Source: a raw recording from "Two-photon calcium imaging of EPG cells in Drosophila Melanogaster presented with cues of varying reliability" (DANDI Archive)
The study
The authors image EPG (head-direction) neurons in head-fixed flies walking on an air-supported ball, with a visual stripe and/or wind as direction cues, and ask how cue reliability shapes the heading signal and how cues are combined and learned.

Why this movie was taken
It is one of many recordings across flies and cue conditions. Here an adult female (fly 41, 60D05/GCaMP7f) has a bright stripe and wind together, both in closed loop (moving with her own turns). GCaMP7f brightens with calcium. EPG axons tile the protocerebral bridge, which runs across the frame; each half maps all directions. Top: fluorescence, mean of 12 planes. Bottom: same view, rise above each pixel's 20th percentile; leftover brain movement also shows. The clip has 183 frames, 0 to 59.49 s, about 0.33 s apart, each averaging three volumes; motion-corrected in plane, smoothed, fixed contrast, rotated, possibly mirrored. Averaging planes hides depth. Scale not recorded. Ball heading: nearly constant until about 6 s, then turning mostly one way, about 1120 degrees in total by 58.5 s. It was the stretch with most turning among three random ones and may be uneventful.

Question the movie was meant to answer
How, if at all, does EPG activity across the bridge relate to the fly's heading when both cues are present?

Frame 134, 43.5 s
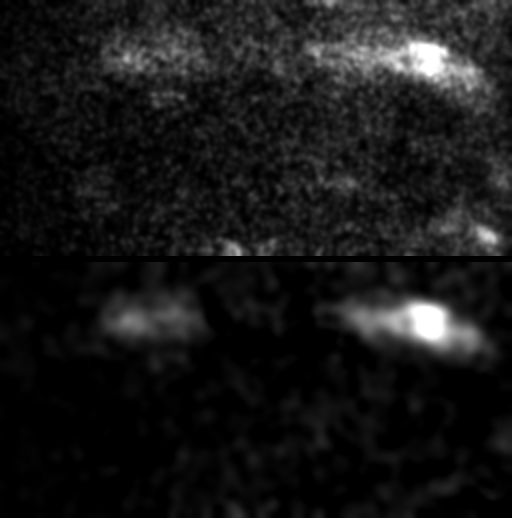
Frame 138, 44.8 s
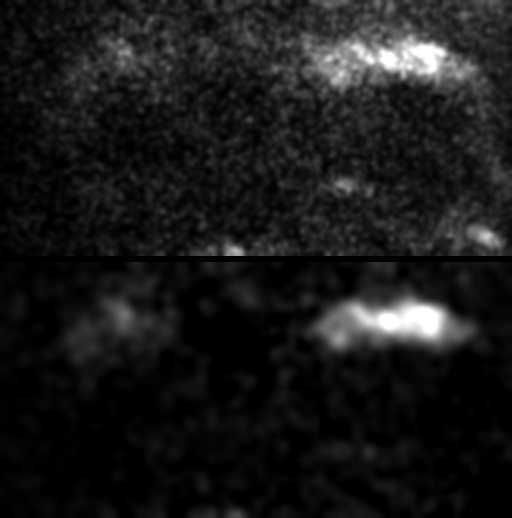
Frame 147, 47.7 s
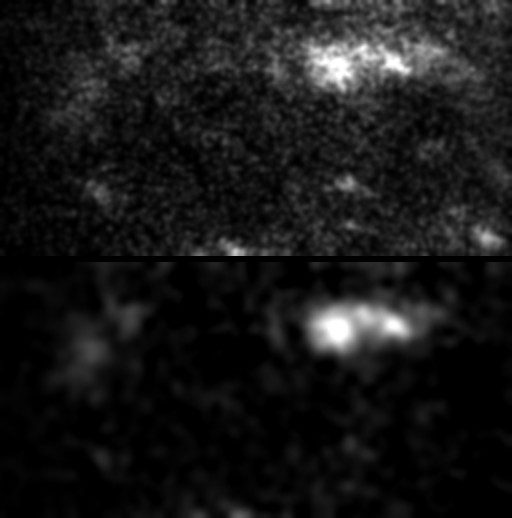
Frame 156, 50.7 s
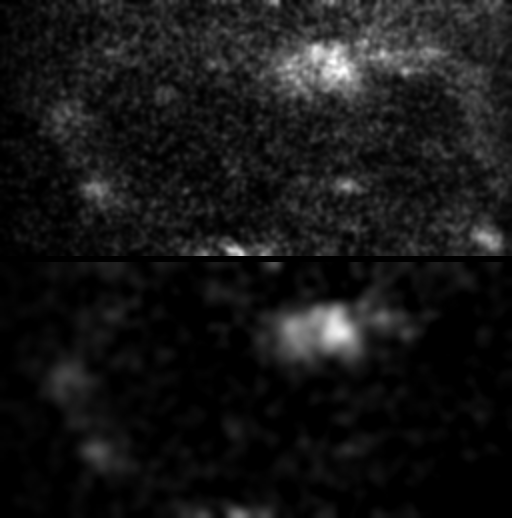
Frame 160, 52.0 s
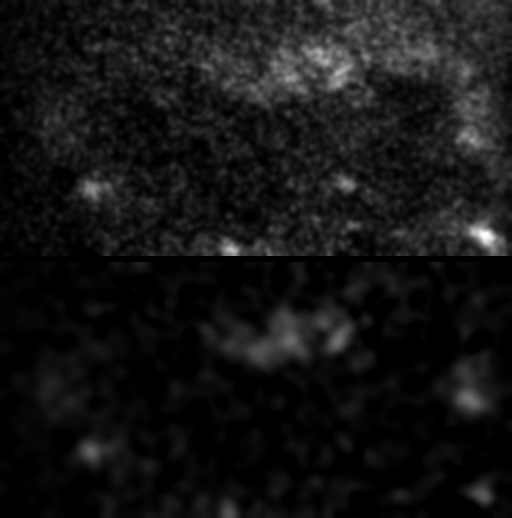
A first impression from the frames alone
A large lead of the bump over heading builds up, then disappears during the next turn. Seen in frames: the bump travels from the outer-middle to the medial glomeruli between 43.5 and 47.7 s, and later stays low in the outer arm through 52-56 s. From the notes' heading values: the bump led by up to 70-90 degrees and agreed within about 10 degrees by 55.6 s, having moved less than she did in a turn of about 60 degrees. Inference: pure self-motion integration would preserve the lead, so stripe and wind input may have realigned the bump while she turned. Alternatively, spacing between glomeruli is uneven, so the lead belongs to this map position; a smaller lead at the same place in earlier circuits favours that. The two explanations predict different things for repeated circuits.

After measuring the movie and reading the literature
Compass lead mostly repeats at one map position
In one fly, the brain compass seemed to run ahead of her turning and then be put right, but a lead at the same place came back in all three full circles she made, and the smaller mismatch left over is not clearly different from the compass's ordinary wobble.

What could not be tested comes first: there is no darkness, cue jump or repeated two-cue block for this fly, so the claim that stripe and wind realigned the compass rests on one event.

In a fly's compass, a bump of EPG activity should turn once for each turn of the body. Over about 3.1 turns it does: 1104-1128 deg of bump travel against about 1120, in both halves of the bridge. Within each turn it does not keep step. The lead the reader saw after 43.5 s is real in the pixels. It peaks at 66-86 deg and is about zero from 55.5 s, with phase noise of about 2 deg and no image shift to blame. Most of it had gone by 54 s, before the last turn.

Is this an error that builds up and is then corrected? Mostly not. A lead returns at the same place in 3 of 3 circuits: 70/74/82 deg at heading 180 after allowing 0.4 s of calcium lag. A map rule from any two circuits improves prediction of the third in 3 of 3 cases, which randomised offsets rarely matched (at most 0.2%). Circuit 2 is predicted least well. Some of the lead is not biology: a synthetic, perfectly uniform bump decoded the same way gains about 25 deg there. Averaging 12 planes and projecting a curved bridge could add more. Uneven glomeruli were suspected, but rescaling did not flatten the lead. A truly uneven compass is not excluded.

A remainder exists. At 50-54.6 s the lead is about 20-45 deg above both earlier circuits at matched heading, and the bump undershoots the last 59 deg turn (28-38 deg). So offset is not a strictly fixed function of position, and the reader's refutation test is not met. But held out, the excess is 17-40 deg, residuals of 42-48 deg occur at 21-26 s, and 2-14% of overlapping windows are as large. Cue correction, speed-dependent gain and ordinary wobble all remain.

The pattern is not shown beyond fly 41. Her wind-only clip is similar but weak evidence; fly 32 does not clearly repeat it; in fly 43 the lead differed at similar headings and wandered while she stood still.

The source paper measures offset spread. Visual correction of integration error is established in models and cited data, and position-dependent bump speed was sought in darkness without an apparent signature. This is ordinary imperfect read-out with a small unexplained remainder.

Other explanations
1. Cue realignment of accumulated error (reader's reading). For: the excess disappears; the bump undershoots the last turn; no net slip over 3.1 turns. Against: one event; most of the lead fades at a place where it fades in every circuit; no control available. About 25% as cause of the residual.
2. Decoder and projection. Shown to make about 25 of about 65 deg. Plane averaging, foreshortening and depth brightness could add more; not testable, because planes are already averaged.
3. Uneven glomerular spacing. For: correlation dips 33-53 px apart on the right arm. Against: approximate equal-glomerulus rescaling (three medial boundaries interpolated) left the peak at 83 deg.
4. Real uneven heading-to-ring mapping. Fits the repeats and cannot be separated from 2 and 3, as heading and map position are locked in this clip. About 35%.
5. Calcium lag and slower turning in circuit 3. With 0.8 s lag the excess is still 85/86/75 vs 54/53/38 (circuit 1) and 62/43/0 (circuit 2) at map 300/330/0. Shrinks, not removed.
6. Ordinary wobble, ball slip or the 1.5 s heading samples. Residuals of similar size occur elsewhere. About 40-45% for the residual.
7. Motion or bleaching: no support.

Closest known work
Nearest: PMC11537979 (opened, passages). In flies walking in darkness it asks whether the bump moves faster or slower than the fly depending on ring position and finds no apparent signature. Same question; differs in darkness, ellipsoid body and 8/16-fold structure, against about one cycle per ring here. What is left as new: only a one-fly, once-per-turn offset, part of it decoder-made.
PMC12321575 (opened, source): same data and offset measure, summarised per block.
PMC9286743 (opened, passages): model in which integration error is corrected when vision returns, citing Seelig and Jayaraman 2015; same principle as the reader's inference.
PMC5440168 (opened, passages): E-PG bump tracks heading with drift in darkness.
PMC5328262 (opened, passages): model of compass offset and a 270 deg arena remapped onto the ring.
PMC4704792: tried, not in the open collection.

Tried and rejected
NMF glomeruli split bands unevenly and were not used. Equal-glomerulus rescaling did not shrink the lead. Periods 280/300/320 px, left and right halves, raw, z-scored and dF/F weighting, and PCA phase all gave nearly closed total travel; those traced through time keep the lead.
Against my reading: shifting the warp by -15 to -60 deg fits circuit 3 better or much the same (r up to 0.87 vs 0.76), so the warp is not an exact fixed function. Fly 41 wind-only: r = 0.92 after 24 s but 0.54 overall, imperfect alignment (image correlation 0.73), mostly two clusters, and shifted warps did as well or better. Fly 32: travel matched (-1461 vs -1435 deg) but velocity correlation only 0.42, and the warp predicted the other half at r = 0.31 and 0.57 with little or no fall in residual. Fly 43: bump follows heading at r = 0.96, offset SD 19 deg; the lead was about 46-60 deg near heading 50 at 6-9 s but 2 deg near heading 50 at 49.5 s, and the bump shifted about 10-20 deg while heading stayed at 109, so offset also wanders without turning.

